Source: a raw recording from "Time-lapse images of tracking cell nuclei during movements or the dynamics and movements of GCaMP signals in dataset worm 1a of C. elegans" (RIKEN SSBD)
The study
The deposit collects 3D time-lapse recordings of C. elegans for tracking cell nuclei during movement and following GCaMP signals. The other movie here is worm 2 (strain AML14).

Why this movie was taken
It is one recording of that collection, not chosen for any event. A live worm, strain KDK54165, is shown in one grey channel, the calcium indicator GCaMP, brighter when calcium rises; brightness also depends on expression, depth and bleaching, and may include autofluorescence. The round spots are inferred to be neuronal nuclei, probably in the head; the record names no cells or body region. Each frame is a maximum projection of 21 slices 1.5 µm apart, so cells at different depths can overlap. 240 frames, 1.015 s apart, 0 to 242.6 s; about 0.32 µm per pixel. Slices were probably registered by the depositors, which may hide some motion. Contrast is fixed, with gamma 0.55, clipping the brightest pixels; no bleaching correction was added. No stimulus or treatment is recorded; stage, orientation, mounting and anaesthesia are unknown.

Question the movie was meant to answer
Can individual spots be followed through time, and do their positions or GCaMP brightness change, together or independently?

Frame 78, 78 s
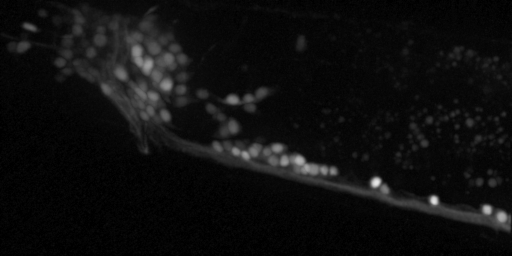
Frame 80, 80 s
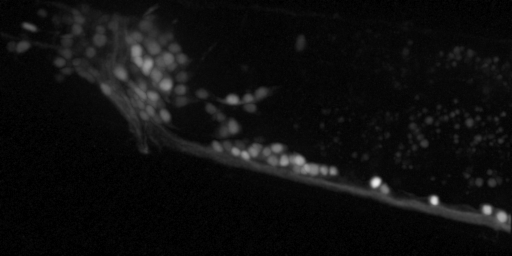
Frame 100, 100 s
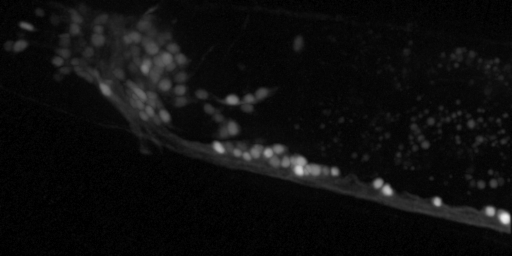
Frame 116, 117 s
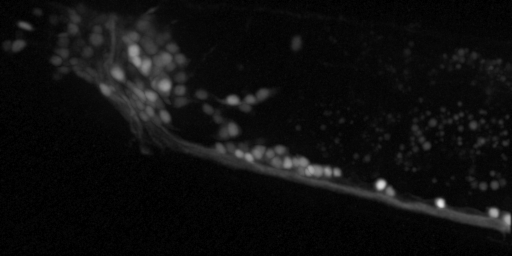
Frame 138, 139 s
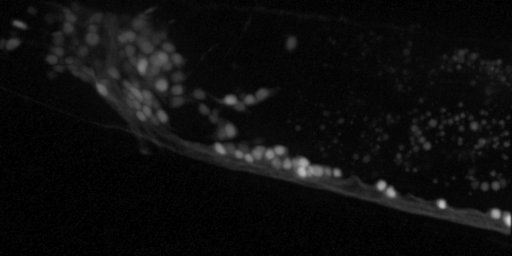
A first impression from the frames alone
A short-lived third phase at each return to the second pattern: marginal axons and a ventral head process light up, then fade while the state persists. Seen: the ventral head process and marginal strands are distinct at 96 s, weaker at 100 s and nearly gone by 104 s. They are distinct at 138-139 s and gone by 145 s, and faintly visible again at 228 s. The second-pattern cell bodies (front and rear-half cells of the ventral row) stay bright after the process has faded. The signal is therefore a pulse at the transition, not a marker of the whole state. Established elsewhere: in other worms, reversals often end in a turn that recruits neurons only briefly. Inference: the two-state description may miss a brief turn-like phase between the states. The process could belong to a head motor neuron with ventral cord connections. It could also be a fast axonal transient that the cell bodies filter out.

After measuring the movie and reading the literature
Nerve fibres flare briefly as worm brain switches
At all four of the switches back to a second activity pattern seen in one worm, fine nerve fibres along the belly, back and underside of the head brightened and peaked within about two seconds and then faded, while three cell bodies of that pattern began to brighten together with the fibres but peaked several seconds later.

The cause is untested: the strands could not be traced to cell bodies, no calcium-insensitive channel or posture is available, and there is one worm.

This anaesthetised worm alternates between two patterns. In the first, a thick fibre in the middle of the ventral cord is bright; in the second, other cord cells and a few head cells. The first reader saw fine strands light up at each return to the second pattern and fade while its cell bodies stayed bright.

The pulse is real at 4 of 4 returns. The process under the head peaks at 41, 33, 24 and 22 standard deviations, against at most 2.7 outside second-pattern visits. It rises about a frame after the mid-cord fibre bottoms out; none of 169 time shifts aligns as well. Cord-margin strands behave alike, and a line along the dorsal edge, which the reader missed, rises one or two frames earlier. Three second-pattern nuclei were at 95-100% of their peak when the process had fallen below a quarter, in 12 of 12 comparisons.

Three results narrow the claim. In the only long return the process holds 23% of its peak and the margins stay visible. In the first visit the process peaks again at frame 10 without a switch. And the nuclei start rising with the process, not after it; only their peaks come 5-11 frames later. This is an onset-weighted signal of the second state rather than a pure marker of transition.

The projection is an unlikely source: head process and dorsal line are isolated on dark background, and gut granules and steady spots do not brighten. For the margins, which overlap the dimming fibre, some unmasking is possible.

Is there a third, turn-like phase? The indicator is targeted to nuclei, so strands probably show leaked indicator and cell bodies a slower nuclear signal. Smoothing the process by 6 s reproduces two nuclei (R2 0.91 and 0.86, against 0.32 unsmoothed). But the nuclei's own decay is 2-3 s, for which R2 is 0.73, and all fits worsen in the last visit. Adaptation of the fibre signal would explain this and was not tested. I found no soma with a brief pulse, but planted pulses of 20% were recovered in only 29 of 131 spots, so a separate ensemble remains possible at about 30%.

Brief motor-neuron peaks at reversal ends are published from cell bodies (PMC7014571), and a dorsal-cord axon is known to rise at such switches (RID). The source paper plots this recording's nuclear traces, by caption; I found no neurites in the passages read. What is left as new is the timing of unidentified neurites in one worm.

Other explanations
1. A separate, brief turn-like ensemble (first reader), about 30%. For: head motor neurons are reported to peak when reversals end, and the pulse starts as the mid-cord fibre bottoms out. Against: it starts in the same frame as state nuclei, persists at low level in the long visit and re-peaks mid-visit 1; dorsal and ventral lines light together, whereas the reported SMDV and SMDD activity is mutually exclusive by turn direction. The absence of a brief soma is weak evidence: of 131 tracked spots only (155,140), on the cord and probably neurite, matches, but planting the pulse in the same spots recovered only 29 of 131 at 20% amplitude, 50 at 30% and 95 at 100%. Such a cell could easily be missed.
2. Pure slow reading by nuclei of one brief axonal event, no adaptation, about 10%. Against: wrong decay time and failure in the last visit.
3. Unmasking in the maximum projection as the mid-cord fibre dims, about 4%. Against: head process and dorsal line lie apart from that fibre and rise from dark background. It may sharpen the margins, which are inside the cord.
4. Motion, depth, focus, display or frame artefact, about 2% (controls).
5. Rhythmic defecation-type event, about 4%. For: spacing 41, 50, 37 frames. Against: nothing in frames 30-90; pulses locked to the switch.

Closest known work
Nearest, opened in part: PMC7014571. Immobilised worms, whole nervous system including ventral cord, switch between forward and reverse command states; in the recordings it pairs with posture (moving worms), SMD motor neurons peak at reverse-to-forward transitions and scale with the turn. Same: two motor states and a brief motor signal at a switch. Differs: identified cell bodies; no neurite pulse in passages read. Left as new: only the timing of unidentified neurites at such a switch, in one worm.
PMC13246447 (opened, passages): ordered sequence of SAA, RMD, SMD, RIV around turns in moving worms; somata.
PMC5120884 (opened, passages): RID, whose axon runs the full dorsal cord, rises in soma and axon on reversal-to-forward switches; no ventral head process described in passages read.
PMC13661047 (opened, passages): AVA, RME, SMDD, SMDV clusters, nuclear GCaMP; no neurites seen.
PMC6173582 (opened, passages): AS motor neurons active in both directions; no switch pulse in passages read.
PMC8009680 (opened, passages): the source recording.
PMC5780044, PMC10617738, PMC10542313 (not opened, abstracts only): A-class motor neurons; turning neurons; GCaMP versions.

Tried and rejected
- Margin/middle brightness ratio: misleading because the middle fibre changes; replaced by ridge contrast. Ridge contrast reads zero in visit 1 although strands are visible there (path off the drifted cord), so it fails that positive control and is used only for visits 2-5; it gives spurious large values when the mid-fibre enters its window (about frames 181, 196-198, 218-220).
- Search for a soma with the brief pulse: low sensitivity by planted control, so downgraded.
- "Nuclei lag at onset": rejected; they start with the process.
- Unfiltered and filtered fits were first compared over different frames; rerun on the same frames.
- Tracking of (300,170) jumped to neighbours; (503,217) leaves the field; neither used.
- Parallel line at +10 not computable.
- Literature searches for neurite versus nuclear calcium in worm neurons returned nothing directly on point.

